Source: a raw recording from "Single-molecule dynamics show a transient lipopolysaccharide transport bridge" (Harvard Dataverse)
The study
The authors film single dye-labelled subunits (LptA, B, C, D or E) of the machine that carries LPS from the inner to the outer membrane in bacteria, inferred to be live Escherichia coli.

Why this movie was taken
It is one of many recordings comparing cells with and without arabinose induction of extra wild-type LptC; this one is induced (concentration unknown). Yellow to white is labelled LptA, the periplasmic subunit (tag and dye unknown), seen by TIRF, which lights only the cell side next to the coverslip. Blue is one inverted phase-contrast still taken about 23 s earlier and repeated in every frame, so it cannot show change and may be offset. One panel; 150 frames, 0.10 s apart, 0 to 15.2 s, from a 51 s recording; 30.7 µm spot-rich crop, 0.080 µm per pixel. No stimulus during the movie. Smoothed, static background subtracted, fixed contrast, no bleach or drift correction. Spots can vanish by bleaching, blinking or leaving the lit zone; some may be dye on the glass. Brightness and spot counts are not comparable between movies.

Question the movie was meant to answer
How do single LptA molecules move when extra LptC is induced, compared with uninduced cells?

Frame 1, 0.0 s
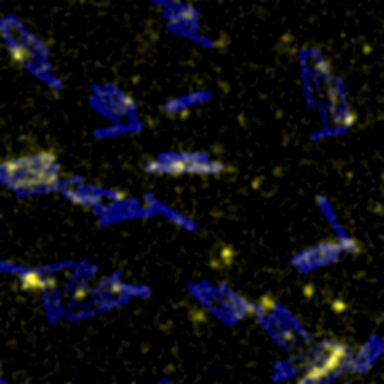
These rod-shaped bacteria, probably live E. coli growing in small side-by-side clusters, keep building an outer membrane whose outer leaflet is LPS. From other work, LptB2FG uses ATP to pull LPS out of the inner membrane and pass it to LptC, which is anchored there by one helix. LptA carries it across the periplasm as a bridge to LptD/E, which inserts it at the surface. An LptA built into a bridge should barely move, because it is tied to both membranes; LptA free in the periplasm should move too fast to form a sharp spot in 0.1 s, and LptA held only by LptC could drift with the inner membrane. Extra LptC might therefore stabilise bridges or draw LptA onto LptC outside complete machines.

At the start, LptA signal is very uneven: many cells carry only one or a few compact spots or a faint haze, while a cluster at one edge and a cell in the lower cluster glow along much of their length, probably from many overlapping labelled molecules. Compact spots suggest slow LptA, but one frame cannot establish binding. Similar bright spots lie well away from any cell, probably dye on glass, so stillness alone will not prove a bridge.

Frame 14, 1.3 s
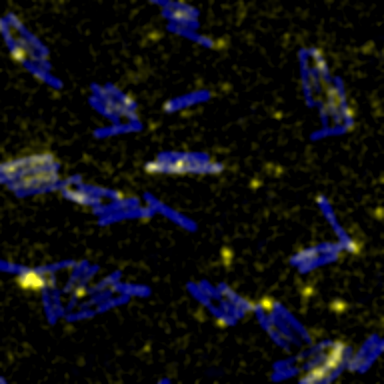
LptA is held in place in some cells over this first second, while at the upper-right cluster's lower edge it stays compact but moves. There a spot slides about 0.8 µm along the cell between 0.4 and 1.3 s, seen in nearly every frame, which fits LptA drifting with the inner membrane, perhaps on LptC, better than a bridge; a hand-over between nearby dyes is less likely but possible. A spot on one cell, an edge spot in the upper-left cluster and one in the long central pair instead stay in nearly the same place to 1.3 s. Free periplasmic LptA should cross much of a cell in that time, so these molecules, if inside cells, are probably tethered, perhaps in bridges. The spots off the cells hold just as still, however, so dye on the glass remains possible.

In the lower central cluster, one LptA spot brightens by 0.4 s, stays within roughly half a micrometre, and is gone by 0.9 s. That confinement fits either a bridge or slow drift; the abrupt loss could be bleaching, blinking or release. Another spot appears at the neighbouring cells' edge by 0.9 s and remains, perhaps a newly captured molecule or a dye recovering from blinking.

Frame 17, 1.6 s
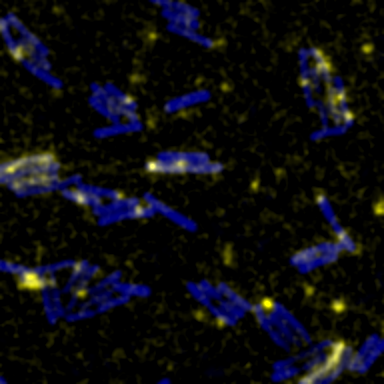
In the upper-right cluster, LptA molecules seem to be in different mobility states side by side. A new LptA spot appears by 1.4 s at one cell's edge and stays within about 0.2 µm to 1.6 s, as expected if LptA is captured in a bridge; a dye recovering from blinking would look the same. On a neighbouring cell, a fainter signal shifts outward by roughly half a micrometre over 0.2 s. If this is one molecule, it is less tightly held, perhaps riding on LptC in the inner membrane, but two molecules blinking in turn could mimic the motion.

In the middle-left cluster, another LptA spot emerges by 1.4 s and stays within about half a micrometre, while the spot at the isolated short cell's pole is gone by 1.5 s. Spots off the cells also appear and fade, so neither event proves binding or release. LptA in the long central pair still holds its place.

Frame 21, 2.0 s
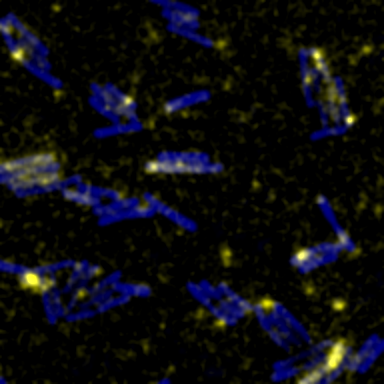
LptA appears to become localised at one cell while fading from compact sites in others, as expected if tethering is local and sometimes short-lived. In the right-hand pair below the upper-right cluster, a haze gives way to an LptA spot near one cell's pole by 1.7 s. The spot brightens until 1.9 s and barely moves, perhaps because LptA has been caught in a bridge, or because a dye recovered or another molecule arrived.

In the upper-right cluster, the edge LptA wanders within roughly 0.4 µm but persists to 2.0 s, so slow drift on LptC remains as plausible as a bridge. Beside it, a compact signal dissolves into haze, hinting at faster LptA, though overlapping molecules prevent tracking. Two spots in the middle-left chain fade nearly in place, which fits bleaching or blinking as well as release. A faint signal is back at a pole of the isolated short cell, so the earlier loss there need not have been release.

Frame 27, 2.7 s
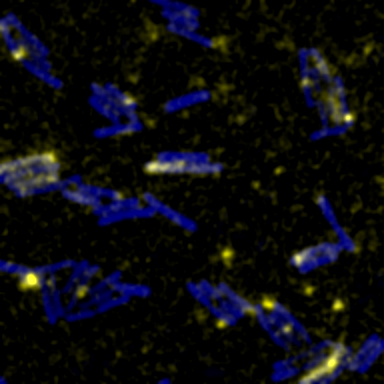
LptA in the right-hand pair now looks less firmly held than I suggested at 2.0 s. Its compact spot near the pole spreads along the cell by 2.1 s, thins to a haze by 2.3 s, then gathers near the same pole by 2.7 s. A single lasting bridge would not do that; several LptA molecules probably move there, perhaps on LptC, with some captured briefly, though blinking and overlap could contribute.

Elsewhere, LptA seems to be held for different times. In the lower central cluster, a spot appears within a cell by 2.1 s, shifts about 0.4 µm at most, then stays nearly still to 2.7 s, as expected of a newly tethered molecule or a reappearing dye. In the long central pair, the mid-cell spot seen until 1.9 s returns to the same site by 2.3 s after about 0.3 s of dimness, and is faint again by 2.7 s, so a blinking dye or repeated capture at one place fits better than a new arrival. LptA at the lower edge of the upper-right cluster now stays within about 0.2 µm, yet it slid along the cell earlier, so this pause need not mean a lasting bridge.

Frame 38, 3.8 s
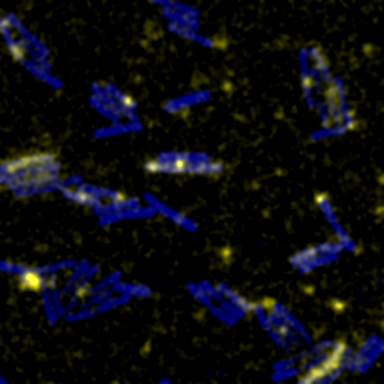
LptA now separates into still, slowly moving and briefly caught molecules. In the lower central cluster, the spot that appeared by 2.1 s persists to 3.8 s but creeps about 0.3 µm sideways, well beyond the jitter of spots off the cells. At the lower edge of the upper-right cluster, LptA slides about 0.6 µm towards the pole between 2.7 and 3.7 s while dimming. Both fit LptA carried slowly in the inner membrane, perhaps on LptC, better than a rigid bridge. By contrast, LptA at one edge of the small cluster left of the isolated short cell stays put while brightening, as a bridge would, though similarly still spots off the cells leave dye on the glass possible.

In the right-hand pair, the polar LptA spot is gone by 2.9 s, leaving haze, which supports brief capture. On the thin cell touching that pair, a spot appears at 2.9 s and is gone by 3.1 s, while LptA signal builds at the far pole to 3.8 s. These could be separate molecules.

In the long central pair, mid-cell LptA returns by 2.9 s, fades by 3.3 s and brightens again by 3.8 s at the same site. Blinking, or repeated capture there, fits better than release or permanent bleaching.

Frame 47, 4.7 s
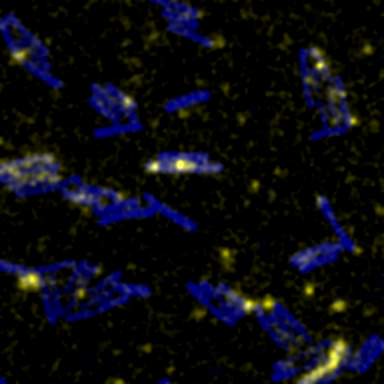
LptA stays visible for roughly 2 s in one cell while creeping slowly and is then lost, while other molecules become localised elsewhere. In the lower central cluster, the spot present since about 2.1 s has moved nearly 0.5 µm in all when it brightens at 4.1 s; it is gone by 4.3 s and does not return by 4.7 s. Slow travel over this range suggests LptA attached to something mobile in a membrane, such as LptC, more than a fixed bridge. The abrupt end fits bleaching as well as release, so 2 s is only a minimum binding time. At the neighbouring cell's pole, LptA signal strengthens and stays put to 4.7 s, perhaps through new capture.

In the upper-right cluster, LptA sharpens into a spot by 4.3 s and barely moves for 0.4 s, as expected of tethering, while the signal on the adjacent cell dims. The thin cell's polar signal fades nearly in place.

In the long central pair, mid-cell LptA dims by 4.4 s and returns at the same site by 4.7 s, now flanked by signal along the cell. This supports blinking or repeated capture there.

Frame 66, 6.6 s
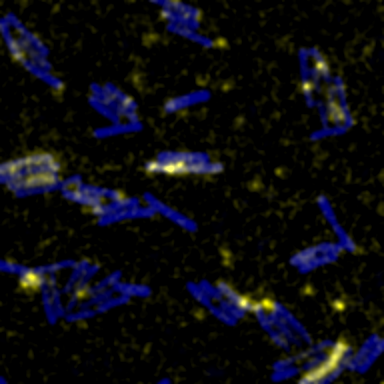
LptA keeps still at some sites while sliding along another cell's edge. In the upper-right cluster, the spot that sharpened by 4.3 s is still within about 0.2 µm of its place at 6.6 s, as a bridge anchored in both membranes would be. On that cluster's opposite edge, where LptA has come and gone since about 1.5 s, a compact spot slides about 0.8 µm along the cell from 4.9 to 5.7 s, then part of the way back by 6.6 s. It is followed in every frame, so slow drift with the inner membrane, perhaps on LptC, is the simplest reading. The lower-edge signal fades.

In the long central pair, mid-cell LptA elongates by 5.5 s and by 6.2 s resolves into two spots about 0.8 µm apart, one still at the old site. A second molecule held nearby therefore explains the change better than travel of the first.

LptA at the facing poles in the lower central cluster brightens by 5.0 s, dims at 5.7 s and recovers nearby. A spot off the cells dims sharply at 5.3 s and recovers, so blinking alone could explain such losses. In the isolated short cell, LptA becomes localised near one pole by 6.1 s and stays, though flickering.

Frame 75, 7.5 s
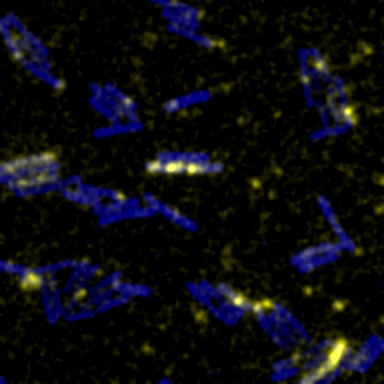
LptA becomes newly localised in the lower cell of the upper-right cluster: haze there gives way to a compact spot at the cell edge by 6.9 s, which stays within about 0.4 µm to 7.5 s. Capture in a bridge or on LptC would do this, as would a dye recovering from blinking. Of the two longer-lived spots above it, the one on the opposite edge moves a further 0.5 µm or so along the cell while fading, whereas the other stays within about 0.1 µm. Mobile and tethered LptA thus seem to sit within a few micrometres of each other.

In the long central pair, another LptA spot emerges by 7.2 s about 1.5 µm from the one that appeared near mid-cell by 6.2 s, and both then hold their places. Several separately held molecules are therefore likely along this one cell.

At the facing poles in the lower central cluster, the LptA signal spreads between the cells, then sharpens by 7.5 s roughly 0.4 µm from its earlier site. Slow drift on LptC is possible, but overlapping, blinking molecules would look alike.

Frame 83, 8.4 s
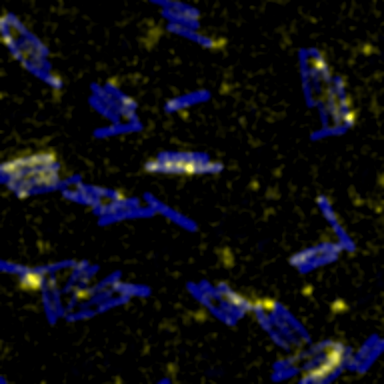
LptA in the lower central cluster is held at one site and then abruptly lost. The spot near one facing pole stays within about 0.2 µm until 8.3 s, which suits tethering better than the slow drift I allowed at 7.5 s, but by 8.4 s only haze remains along that cell. Release from a bridge into faster motion could do this, but so could bleaching that exposes other, mobile molecules. LptA at the neighbouring pole persists, so the two are probably held independently.

In the lower cell of the upper-right cluster, the edge signal resolves into two spots by 8.1 s, and the lower one dominates at 8.4 s. At least two LptA molecules therefore probably sit there, so not all its apparent wandering need be motion of one.

In the long central pair, one spot is lost into haze by 8.0 s while the other flickers at nearly the same site, consistent with blinking or repeated capture. LptA at the thin cell's free pole only fluctuates at the site where it has been seen from the start, so nothing new need have bound there.

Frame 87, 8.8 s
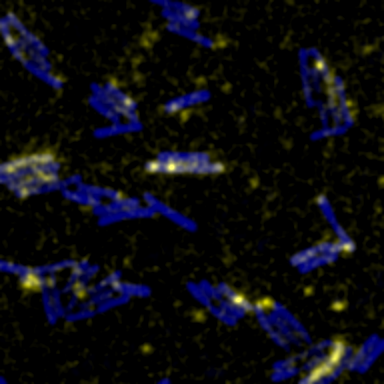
LptA near the facing pole in the lower central cluster becomes localised again almost where it was lost: a bright spot is back by 8.5 s and holds within about 0.1 µm to 8.8 s. The loss I read at 8.4 s as possible release or bleaching therefore need not have been either. A tethered molecule that blinked for about 0.1 s is the simplest explanation, though quick recapture or a second LptA at that site would look alike.

In the upper-right cluster, the edge spot on the lower cell dims at 8.6 s and is gone by 8.7 s without visible travel, while the upper one persists, again suggesting independent molecules.

In the long central pair, one spot gives way to extended signal, and by 8.6 s another holds about 1.5 µm away. Separate LptA molecules, each briefly held, seem likelier than one moving and stopping, but overlap prevents proof. LptA also builds up from 8.7 s where the thin cell touches the right-hand pair, too recently to judge binding.

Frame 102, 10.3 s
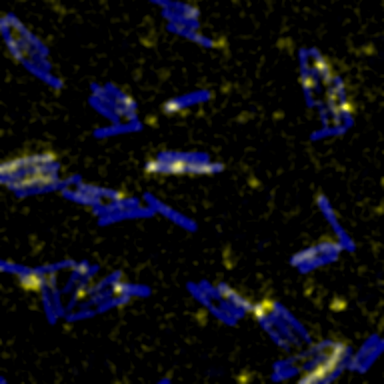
LptA in the lower central cluster is again held for over a second and then lost: the spot that returned at 8.5 s keeps its site to 10.1 s and is gone by 10.3 s, leaving haze along the cell. After the earlier blink and return, another dark interval is as plausible as release or bleaching. At the neighbouring pole, LptA signal resolves by 9.8 s into two spots under 1 µm apart, both still there at 10.3 s. At least two molecules therefore probably sit there, and some earlier apparent drift may have been their alternating brightness.

In the upper-right cluster, the lower cell's edge spot is back by 9.0 s, so its loss at 8.7 s need not have been release. A second spot shares that edge from 9.1 to 9.6 s, about 0.8 µm away. The one that remains shifts roughly 0.5 µm along the cell by 10.0 s, which fits slow drift on LptC, although the two may have traded brightness. LptA also appears on the opposite edge by 9.8 s and remains for half a second, while the upper spot keeps its place throughout, as tethering predicts.

LptA near the isolated short cell's pole, visible since about 6.1 s, is brightest at 10.3 s. LptA where the thin cell meets the right-hand pair is gone by 9.0 s, too brief to imply a stable bridge.

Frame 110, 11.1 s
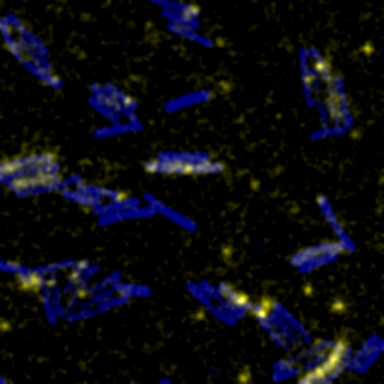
LptA in the lower central cluster becomes localised again near the facing pole where it was lost by 10.3 s: haze persists along that cell until 10.8 s, then a compact spot is there at 11.0 and 11.1 s. After most of a second, recapture of a mobile LptA or arrival of another is plausible, but a longer dark state of the same dye is not excluded. At the neighbouring pole, one of the two LptA spots dims by 10.6 s and brightens again by 11.0 s within about 0.3 µm, while its partner stays, supporting two separately held molecules, at least one probably blinking.

In the upper-right cluster, the lower cell's edge spot is lost between 10.7 and 10.8 s, leaving haze along the cell. Release could do this, but so could a dark dye exposing other, mobile LptA. The upper spot still holds, as a bridge would. LptA at the isolated short cell's pole fades by 10.6 s without visible travel and is gone at 11.1 s.

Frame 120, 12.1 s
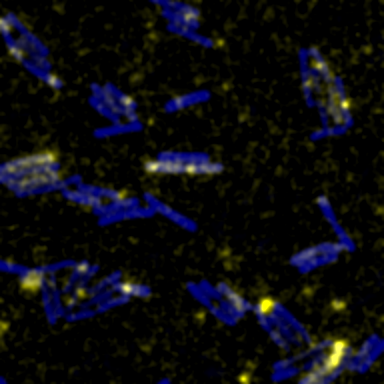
LptA in the lower central cluster is lost from one facing pole while signal becomes concentrated at the other. The spot that returned at 11.0 s holds its site to 11.4 s, dims by 11.6 s and is gone by 11.8 s, leaving haze along the cell, as after its earlier losses. At the neighbouring pole, the two LptA spots merge by 11.6 s into one much brighter spot at the outer site, which holds to 12.1 s. One molecule may have moved about half a micrometre to join the other, or one may have gone dark as another arrived. The bright spot lies at or just beyond the cell outline, so dye on the glass is also possible.

In the upper-right cluster, LptA reappears at the lower cell's edge by 11.4 s and stays within about 0.4 µm to 12.1 s, which fits recapture or a dye recovering. The upper spot flickers in place, as a tethered, blinking molecule would. In the isolated short cell, LptA is compact again by 11.6 s, but about 0.5 µm farther from the pole than the site lost by 11.1 s. Another molecule, or the same one caught elsewhere, explains that better than a dye recovering in place.

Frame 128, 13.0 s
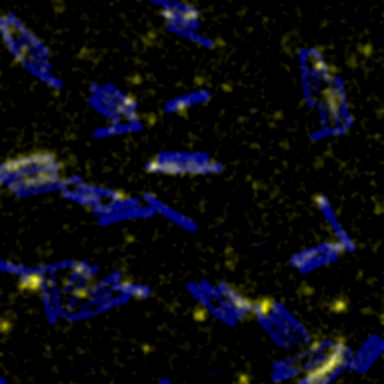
LptA in the upper-right cluster is again lost from one site while another holds. The lower cell's edge spot stays within about 0.3 µm to 12.5 s, is dimmer by 12.6 s, and has given way to haze along the cell by 12.9 s. This is the same ending as near 10.7 s, so release into faster motion or a dark dye remain equally possible. The upper spot keeps its place, as a bridge would.

LptA in the long central pair is lost mid-cell by about 12.4 s, but the molecule or molecules near one pole hold to 13.0 s. In the isolated short cell, LptA dims near 12.2 s and is bright again by 12.5 s, within about 0.3 µm of where it reappeared at 11.6 s, so the dimming was probably a blink or a brief exchange. It stays to 13.0 s.

In the lower central cluster, LptA haze concentrates toward the facing pole by 12.5 s but stays too diffuse to show capture. The neighbouring bright spot holds its site while varying in brightness, as does a spot off the cells, so dye on the glass remains possible.

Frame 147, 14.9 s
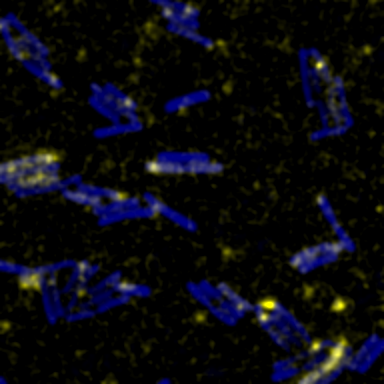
LptA in the lower central cluster again passes from haze to a held state and back. Its signal near the facing pole condenses into a compact spot by 13.9 s, holds to 14.3 s, dims at 14.6 s and is mostly haze by 14.9 s, consistent with brief capture and release or with a blinking dye among mobile molecules. At the neighbouring pole, a second spot inside the cell separates by 13.9 s from the bright outer one, about 1 µm away. Both persist to 14.9 s, the inner one shifting about 0.3 µm. This makes separate molecules, one dark for a while, likelier than the joining by movement I allowed at 12.1 s. Where this cluster meets the strongly labelled cells, another LptA spot flares from 13.3 to 13.7 s, dims, and returns by 14.3 s within about 0.3 µm, so capture or blinking recurs there too.

In the upper-right cluster, the upper spot still holds, as a bridge would, while haze in the lower cell thins without a lasting spot. LptA in the isolated short cell is lost by 14.3 s, whereas polar LptA in the long central pair persists. Held and mobile LptA thus coexist, but whether extra LptC shifts that balance needs the uninduced cells.

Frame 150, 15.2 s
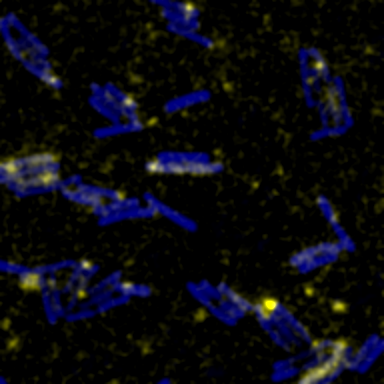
LptA stays in the same mix of held and mobile states over this last 0.3 s. In the lower central cluster, the remnant near the facing pole is gone by 15.0 s, leaving only haze along that cell, which completes the loss begun at 14.6 s without telling release from a dark dye. At the neighbouring pole, the inner LptA spot fades in place by 15.2 s while the outer one stays bright, again pointing to separate molecules. A spot off the cells flares at 15.0 to 15.1 s and dims by 15.2 s, so dye on the glass can copy such brief changes.

In the upper-right cluster, the upper LptA still holds, though dimmer, as a bridge would, while the lower cell carries a streak of haze, probably mobile or overlapping molecules. Polar LptA in the long central pair also persists. Whether extra LptC lengthens these holds, or moves LptA onto LptC outside bridges, cannot be judged without tracks from uninduced cells.

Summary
In other work, LptB2FG uses ATP to pull LPS from the inner membrane and passes it through LptC and LptA to LptD/E, which inserts it at the cell surface (PMC10794137). An LptA built into this bridge should barely move. LptA off the bridge should diffuse, more slowly if carried on LptC.

Here labelled LptA was in a mix of still, slowly moving and hazy states throughout, with no clear overall shift. Several spots stayed within about 0.1 µm for the whole 15.2 s, at a pole in the long central pair and at an edge of the small cluster left of the isolated short cell; one in the upper-right cluster did so from 4.3 s on. Others stayed compact but moved: along two edges of the upper-right cluster, LptA slid about 0.8 µm in roughly a second (0.4–1.3 and 4.9–5.7 s), and one spot in the lower central cluster crept nearly 0.5 µm in 2 s. Near one facing pole there, LptA was held from 8.5 to 10.1 s, lost by 10.3 s, back at 11.0–11.4 s, and held again around 13.9–14.3 s, with haze between. Such exchanges suggest capture and release, but blinking or bleaching explains many equally well.

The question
Largely, but provisionally. With extra LptC induced, some LptA is tethered for many seconds, some drifts, and some forms haze, probably mobile or overlapping molecules. The drift, apparently about 0.02–0.08 µm² per second, is at or below the low end of that measured for a single-helix inner-membrane protein (0.05–0.40; PMC4276291), so LptA carried in that membrane is plausible; LptC as the carrier is inferred, not seen. Two uninduced recordings look different: well-separated spots on cells lasting a second or more roamed over 0.3 µm in 0–3% of tracks, against 19–31% in four induced recordings, this one included, and were typically as still as dye off the cells. Extra LptC therefore goes with more mobile LptA rather than more fixed bridges, as expected if it draws LptA onto LptC outside complete machines. The contrast held at three brightness cut-offs, but it rests on few spot-rich fields with different labelling densities, and crowding could inflate apparent motion. LptC itself was not imaged. Spots are about 20 times denser on cells than off them here, so dye on the glass can explain only a minority.

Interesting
1. LptA signal differs sharply between touching cells: in the long central pair, one cell carries it throughout while its neighbour stays nearly dark. Labelling, LptA level, arabinose response or contact with the glass could differ. The difference is clear, its cause unknown. Measure total LptA and LptC per cell in two colours, with widefield imaging.

2. LptA returns near one facing pole after dark gaps of about 0.1 s, 0.7 s and roughly 2 s. The site may hold a stable LptC or LptD complex that recaptures LptA, or one dye may blink. Confidence is low. Image LptD or LptB there in a second colour, and measure blinking in fixed cells.

3. Compact LptA falls into at least two kinds, spots fixed for up to the full 15.2 s and spots sliding along the cell. This could reflect a full bridge and LptA on LptC alone. That both exist is fairly certain, their identity is not. Track LptA and LptC together in two colours, titrate arabinose, and use LptA mutants that cannot bind LptC or LptD.

